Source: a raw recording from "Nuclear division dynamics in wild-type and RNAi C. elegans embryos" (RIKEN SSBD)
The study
A collection of 3D time-lapse DIC recordings of early C. elegans embryos, either wild type or with one gene silenced by RNAi, made to measure nuclear division dynamics.

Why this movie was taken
It is one recording of many, and was not chosen for what it shows, so it may be uneventful. It films one embryo after RNAi of C07A9.2; the collection also holds another C07A9.2 RNAi recording and wild-type (N2) ones. Imaging is label-free DIC: there is no fluorescent marker, and grey levels show optical relief, not a molecule. The six panels are six focal planes of the same embryo, 3.5 µm apart, in reading order, so a nucleus can pass from one panel to the next. The caption gives 0.158 µm per pixel. There are 179 frames, 40 s apart, from 0 to 118.7 min; time since fertilisation is not recorded and anterior is not marked. Each frame was shrunk and divided by its median brightness, so overall brightness changes over time cannot be read. 107 frames are missing and black, leaving about 72 usable; black frames are gaps in the copy, not events.

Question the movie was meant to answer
When and where do nuclei divide in an early embryo in which C07A9.2 has been silenced, and how does this compare with wild type?

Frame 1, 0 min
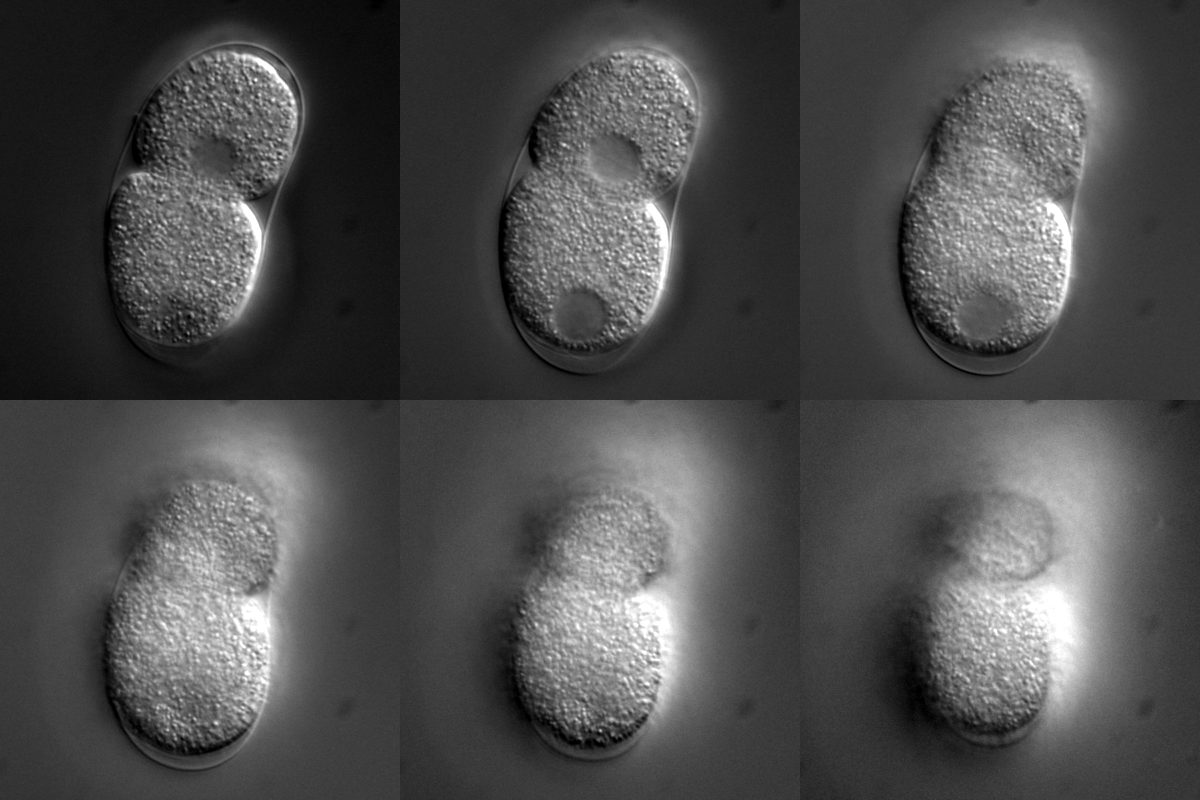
The embryo is most likely still a single cell, preparing for its first mitosis. A *C. elegans* zygote normally starts with an egg and a sperm pronucleus at opposite ends. Sperm-derived centrosomes help set the posterior pole, actomyosin flows toward the anterior and PAR proteins sort into opposing cortical domains. Microtubules and dynein then bring the pronuclei together, and the spindle divides the cell into a larger AB and a smaller P1.

Here two smooth nuclei stand out because they exclude the refractile yolk granules. One sits just beside a deep waist and the other near the opposite pole, both mainly in the second and third planes. The cytoplasm runs through the waist with no clear membrane across it, so I read this as pseudocleavage, a transient actomyosin constriction, rather than a finished two-cell stage. The nucleus at the waist would then be the egg pronucleus migrating toward the sperm pronucleus, which puts posterior at the end holding the latter. Pronuclear meeting followed by furrow relaxation would confirm this.

C07A9.2 encodes a homologue of the splicing factor BUD31, so its loss could probably act indirectly, through other gene products. The recording tests whether division timing or position changes; nothing here is clearly abnormal so far.

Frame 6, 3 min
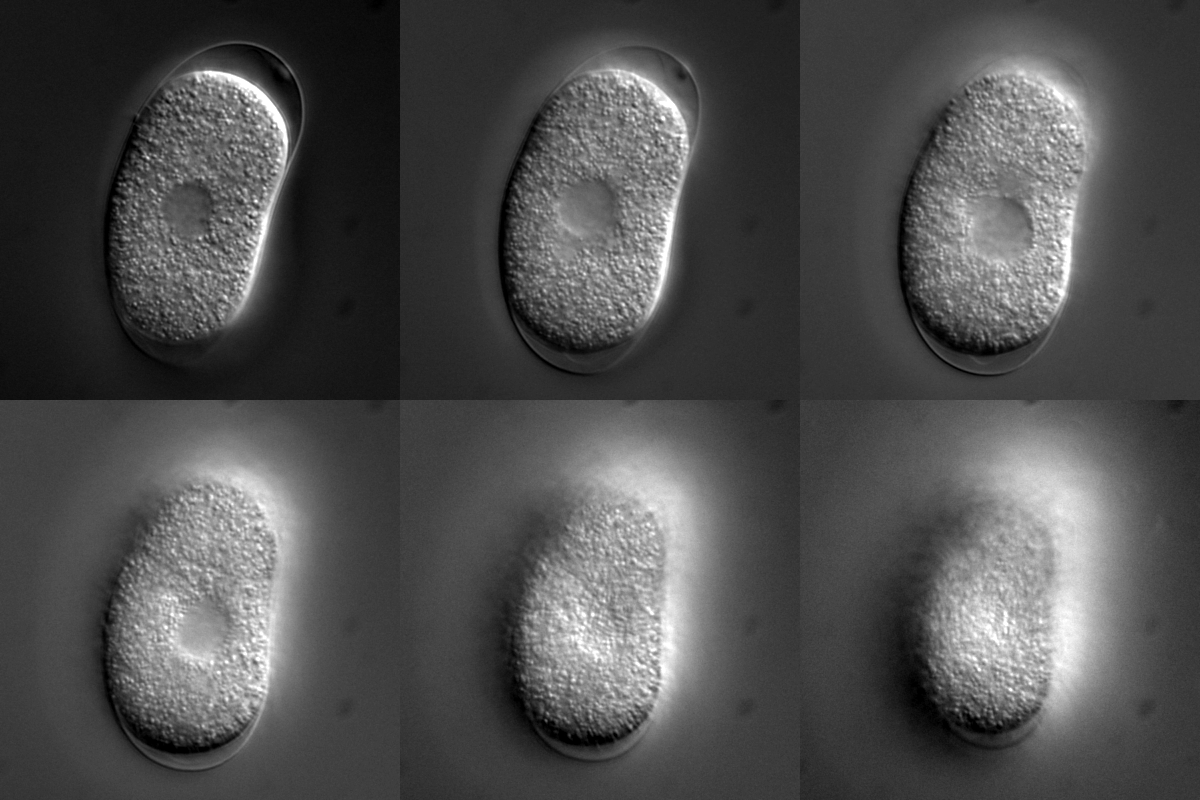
The zygote has brought its two pronuclei together and carried them to the cell centre, which confirms the one-cell reading. By 1 min the egg pronucleus had crossed the waist and pressed against the sperm pronucleus in the posterior half, forming a sharp boundary. The sperm pronucleus had also left its pole. In wild type, dynein pulling along sperm-aster microtubules drives this meeting and then centration.

By 3 min the pair sits midway along the cell. The pronuclei, previously aligned roughly along the long axis, now lie mostly one above the other in depth, across that axis. This fits the known rotation that places the centrosomes on the anterior-posterior axis. Granule-poor patches beside the pair may be centrosomal asters, though an out-of-focus pronucleus could look similar.

The pseudocleavage furrow has relaxed as cortical contractility fell, and the anterior surface has withdrawn from the eggshell. A small body in that gap is probably a polar body, supporting the assigned polarity. Both nuclear outlines remain visible, so no spindle is evident yet.

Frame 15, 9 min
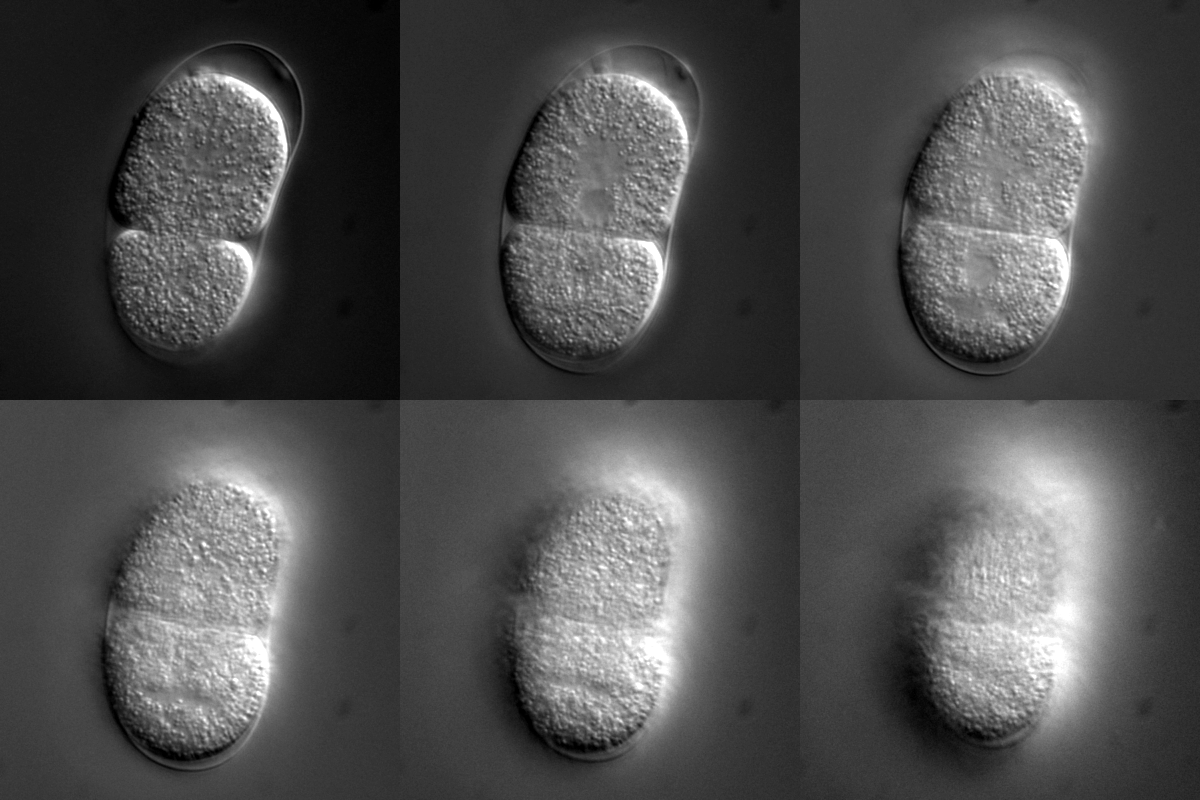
The zygote has completed its first mitosis, dividing unequally into a larger anterior AB and a smaller posterior P1. By 5 min both pronuclear outlines had gone, leaving a yolk-free zone drawn out along the long axis. This indicates envelope breakdown and spindle assembly, and agrees with the earlier rotation.

By 8 min two granule-poor asters lay far apart and the furrow was cutting between them. Anaphase fell between those times, but its onset was not captured. The membrane already crossed the deeper planes while the upper ones remained open, so the actomyosin ring closed unevenly, as is common in wild type.

At 9 min a partition spans the embryo, and each daughter is rebuilding a small nucleus near it, AB's one plane above P1's. Clear centrosomal areas lie outward of the nuclei, with P1's broad and flattened. In wild type, stronger posterior cortical pulling displaces the spindle and flattens that centrosome. The asymmetry therefore suggests that PAR-dependent force generation still works after C07A9.2 RNAi.

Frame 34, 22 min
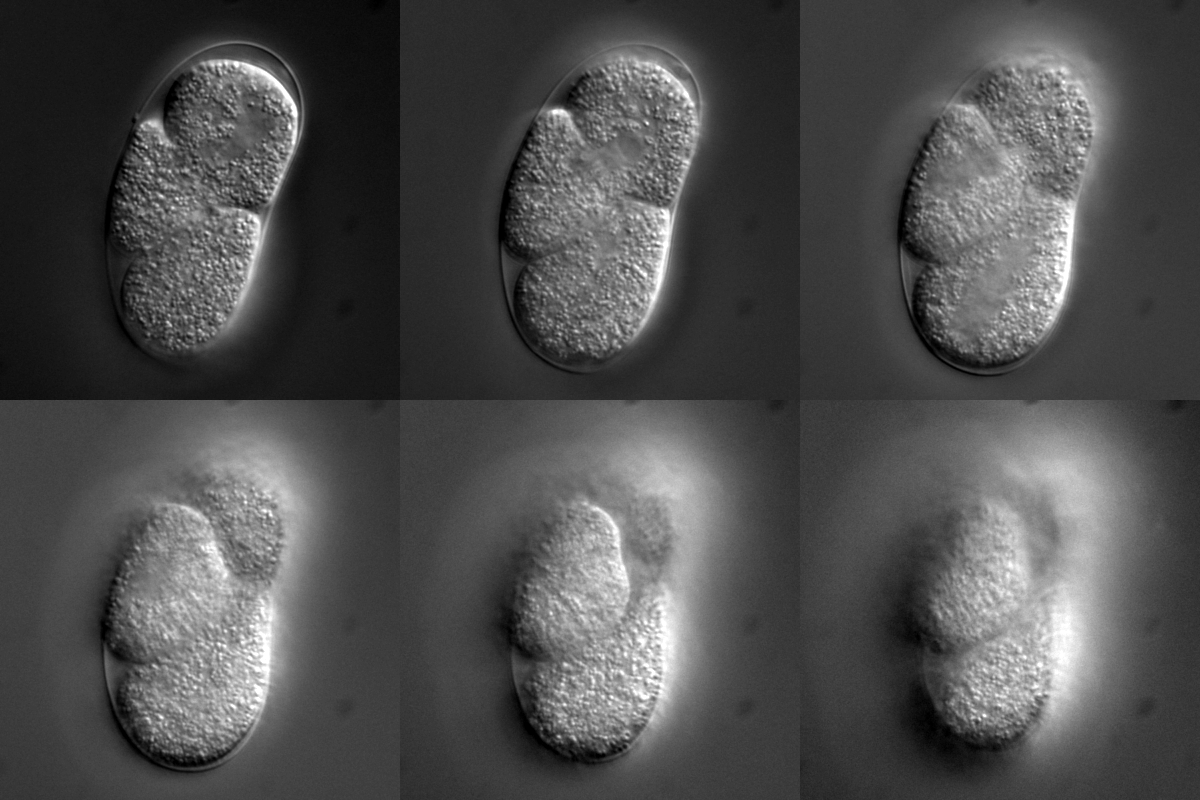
AB is cleaving ahead of P1, so the normal order of division is preserved so far. Between 9 and 20 min P1 rebuilt its nucleus into a large, yolk-free oval. AB had rounded up by 20 min, with only a small granule-poor centre and no clear nuclear outline, so it was probably already in mitosis.

By 22 min AB is pinching into two. Clear zones run from the anterior daughter in the top plane to its sister in the third plane, so the spindle is tilted in depth. The furrow separates the daughters in deeper planes while cytoplasm still looks continuous above. The deeper daughter lies against one flank, reaching further back; it will probably become ABp, marking dorsal.

P1's oval has become a granule-poor streak along the anterior-posterior axis, suggesting envelope breakdown and a spindle forming after nucleus-centrosome rotation, which fell in the gap. In wild type, PAR-dependent enrichment of PLK-1 and CDC-25 in AB and slower, checkpoint-influenced P1 mitotic entry set this delay of about two minutes.

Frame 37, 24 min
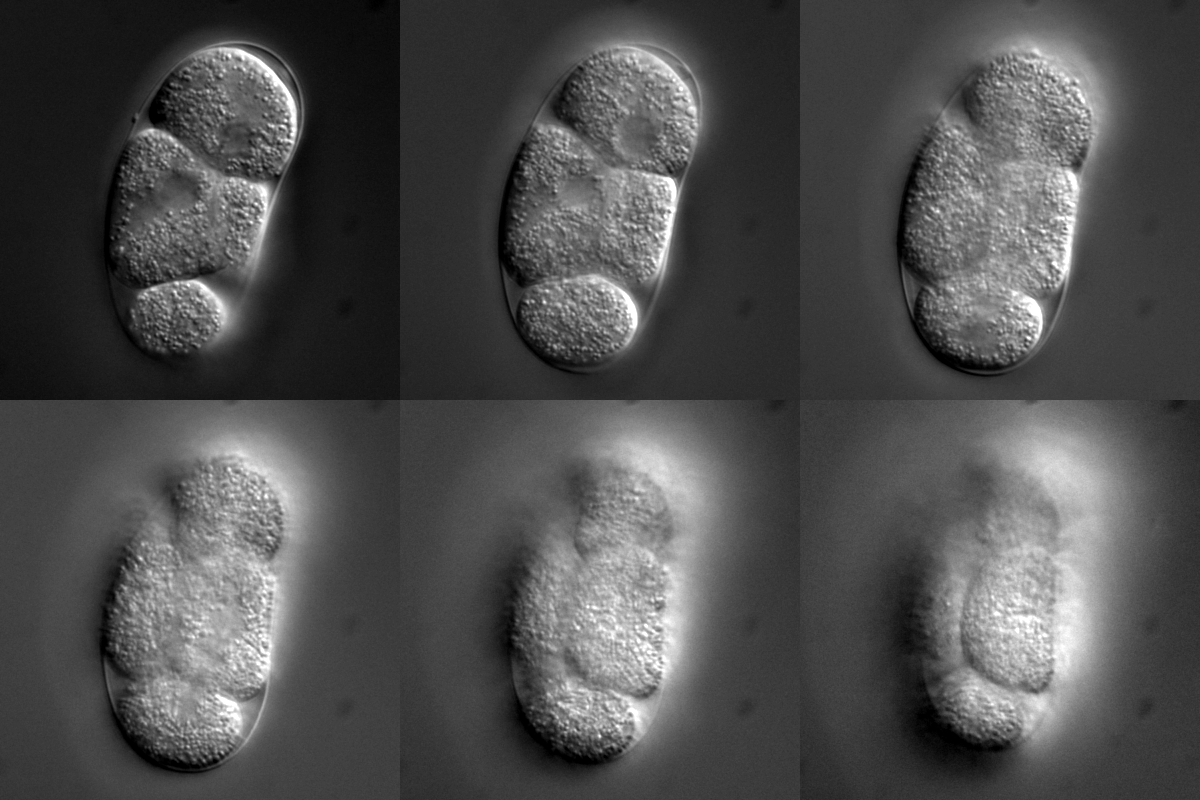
P1 has divided along the anterior-posterior axis, bringing the embryo to four cells. P1 was still undivided at 23 min, but by 24 min membrane separates a small, rounded P2 at the posterior pole from a larger EMS. This unequal outcome suggests that PAR-dependent spindle placement worked again. Cytokinesis itself fell between usable frames.

AB's daughters are fully separated, and each is rebuilding a compact, yolk-free nucleus, visible in the top two planes. ABp has also moved: it lay mainly in the deeper planes along its flank but now reaches the top, while EMS fills the deepest planes on the opposite flank. The cells probably rolled about the long axis as P1 elongated inside the confining eggshell. This supports the ABp identity, with the dorsal-ventral axis now oblique in depth.

ABp and EMS both appear to border P2. In wild type, these contacts let P2 send Notch-pathway signals to ABp and Wnt signals to EMS. Division order and geometry remain essentially normal.

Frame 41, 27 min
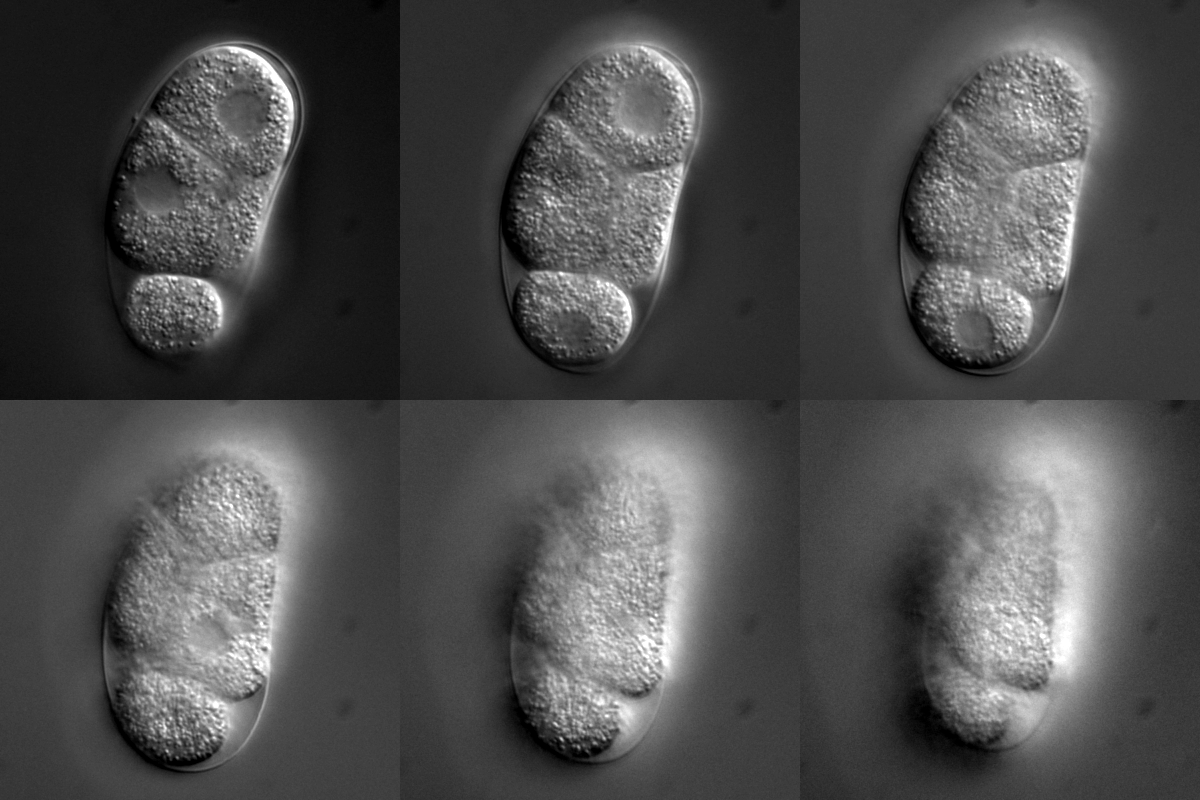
All four cells are in interphase, rebuilding the nuclei they will need for the next round of division. The ABa and ABp nuclei, small and irregular at 24 min, are now large, smooth yolk-free discs. P2 has a smaller round nucleus in the second and third planes, and a less distinct clearing in EMS's fourth plane is probably its nucleus. The larger AB nuclei fit their earlier mitotic exit, though cell size also affects nuclear size. Growth probably reflects nuclear import and chromatin decondensation.

The cells have also relaxed against one another. The notch between ABa and ABp has closed into a straight shared border, and P2's rounded anterior face has flattened against its neighbours. Cortical tension probably fell after mitosis, letting adhesion widen the contacts; in wild type, cadherin HMR-1 contributes to this adhesion. Broader contact could aid P2 signalling, which DIC cannot show. Nuclear reassembly shows no obvious defect after C07A9.2 RNAi.

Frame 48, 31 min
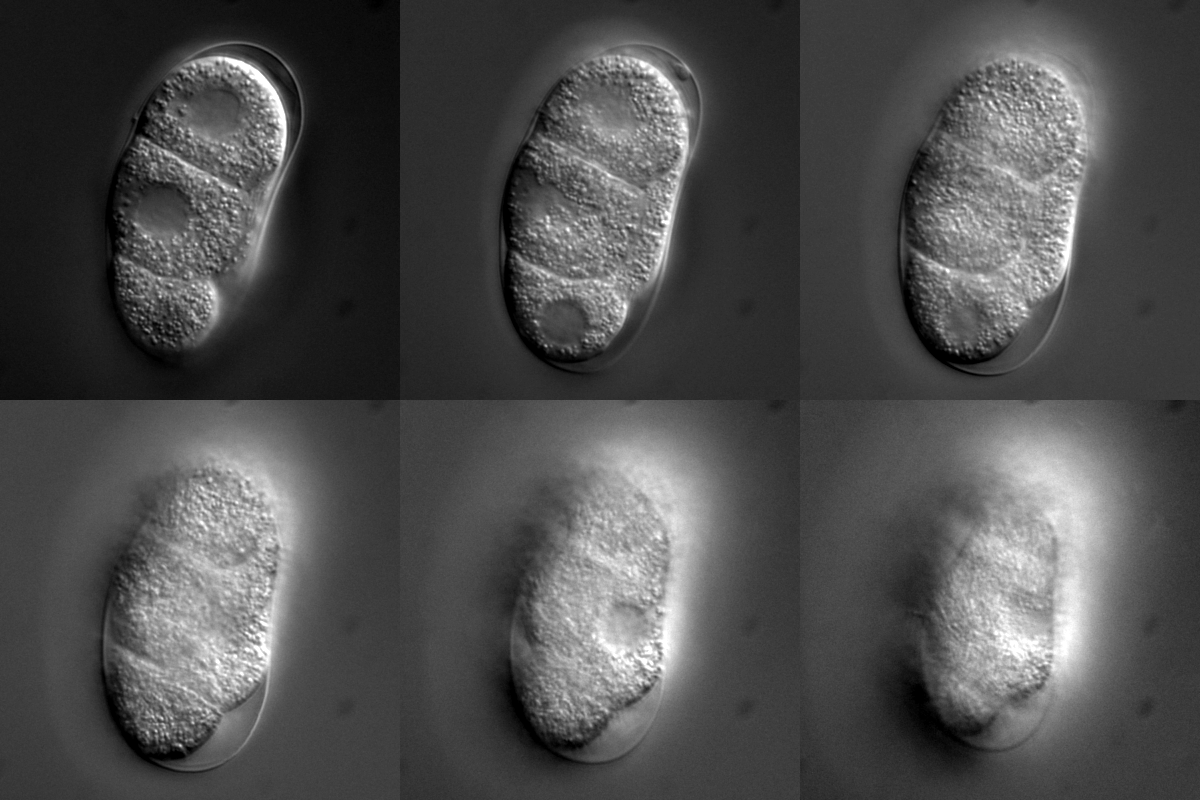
The four-cell embryo is still in interphase or early prophase, and its cells have rearranged while their nuclei prepare for division. P2's nucleus moved up to the second plane as EMS's sank from the fourth to the fifth. These opposite shifts argue against focus drift. ABp now spans most of the second plane, where EMS had occupied one flank, so the cells probably rolled further about the long axis, with EMS, and thus ventral, turning deeper. Most of this fell in the gap after 28 min.

Contacts have also tightened: ABp bulges into a broad, curved border with P2, and ABa has drawn back from the anterior eggshell. Adhesion and cortical tension probably drive this compaction.

ABa's nucleus has become a larger, blurrier oval, and ABp's remains large and round. ABa may be nearing mitosis, with centrosomes at the oval's ends, but tilt could look similar. No envelope breakdown is clear. In wild type, ABa and ABp divide nearly together, before EMS and P2.

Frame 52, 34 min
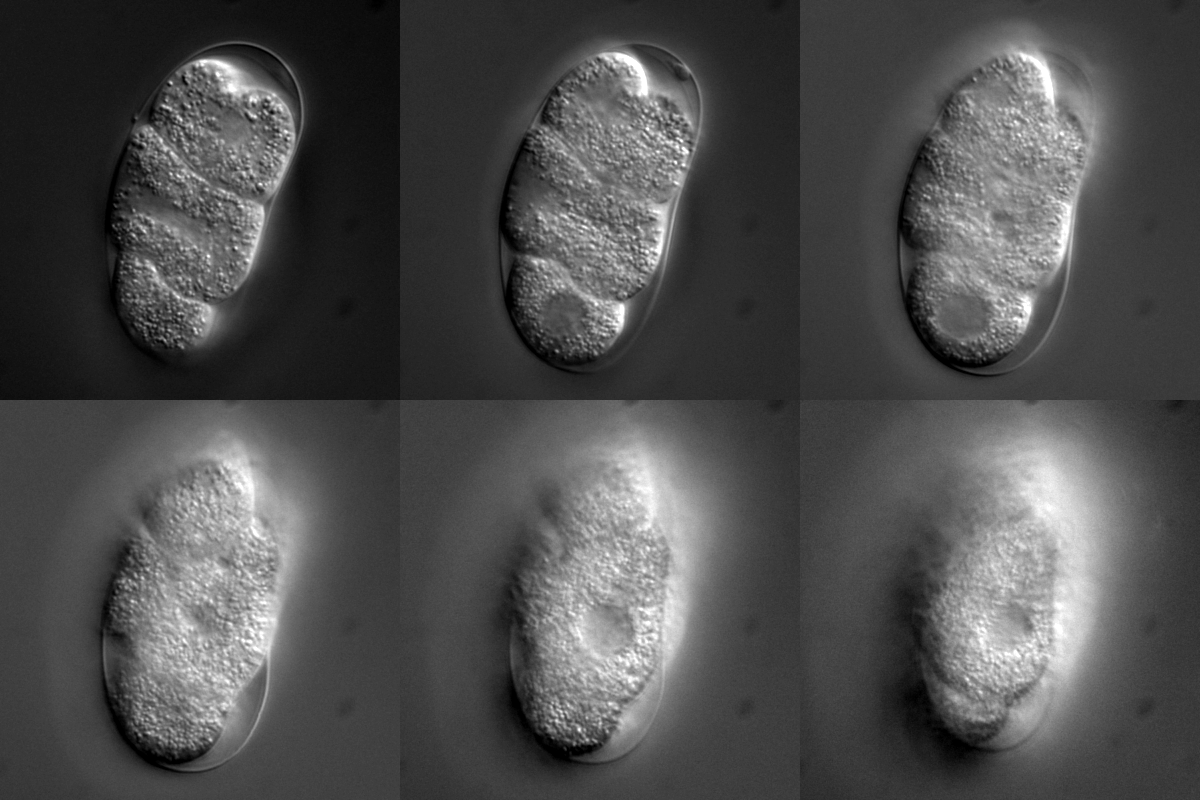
ABa and ABp have entered mitosis nearly together while EMS and P2 remain in interphase or prophase, so the wild-type division order persists after C07A9.2 RNAi. ABa is furthest along: a furrow cuts in from its anterior surface between one lobe in the top plane and another reaching deeper. Each holds a granule-poor centre, probably an aster or re-forming nucleus. Its earlier oval was therefore probably a nucleus close to envelope breakdown.

ABp has lost its round nucleus. A yolk-poor band now crosses the cell, flanked by aligned granules, which suggests a spindle lying across the anterior-posterior axis, with microtubules excluding yolk. No furrow is clear there. Breakdown and anaphase onset in both cells fell between usable frames.

The cell borders have become more notched, probably because mitotic cortical tension has partly reversed the earlier compaction. P2's nucleus now spans the second and third planes, and EMS's is larger and clear in the fifth; both still have intact outlines.

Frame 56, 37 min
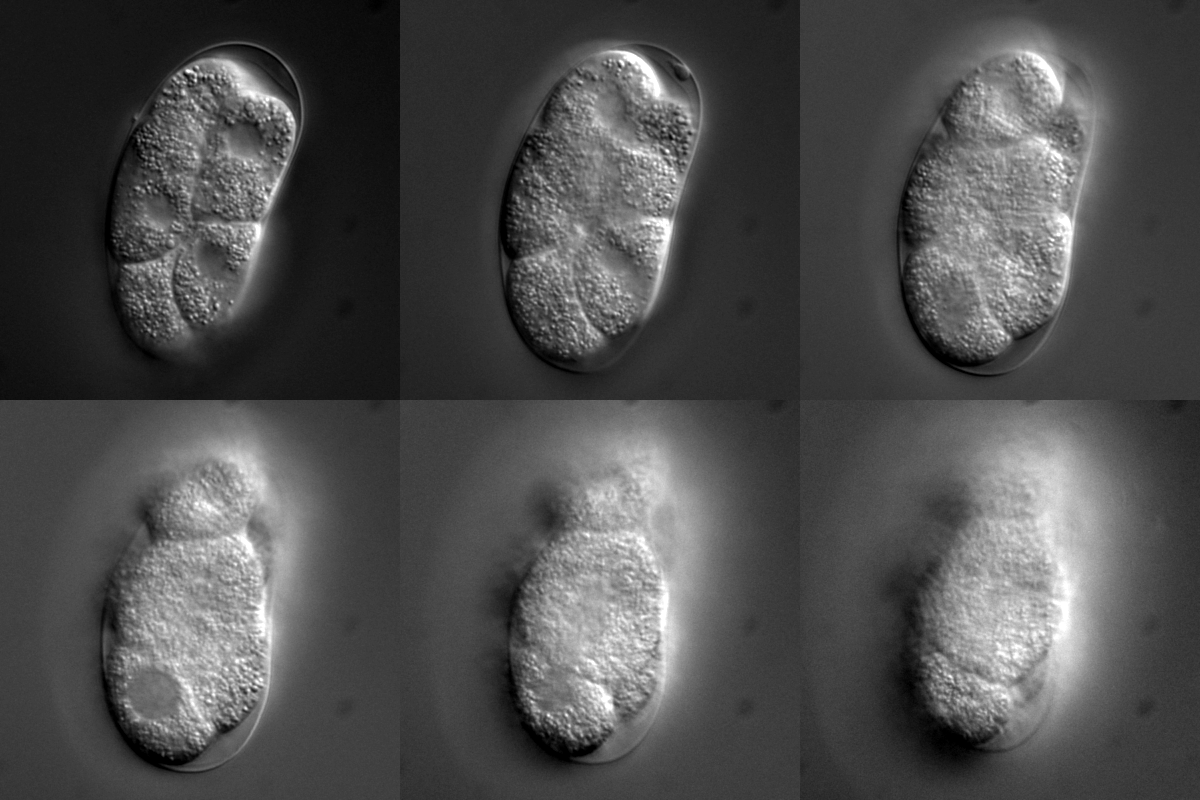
The embryo has reached six cells, and EMS is probably now entering mitosis ahead of P2, still the wild-type order. Both AB divisions are complete: membranes separate each sister pair, and yolk-free nuclei are re-forming, clearest in ABp's two daughters and the shallower ABa daughter. ABp split across the anterior-posterior axis, as its yolk-poor band predicted.

The sisters are skewed rather than level. One ABp daughter lies more anterior, while the other wedges back along P2's flank; ABa's deeper daughter likewise sits ahead of its sister. In wild type, chiral actomyosin flows and spindle skew push the left daughters forward, establishing handedness. With EMS deep, this would be a dorsal view with normal handedness, provided the images are not mirrored.

EMS has lost the sharp nucleus it had at 34 min, leaving only a diffuse clearing, so its envelope has probably broken down. P2's nucleus remains intact but has sunk to the fourth plane, perhaps displaced as the ABp daughter pushed past.

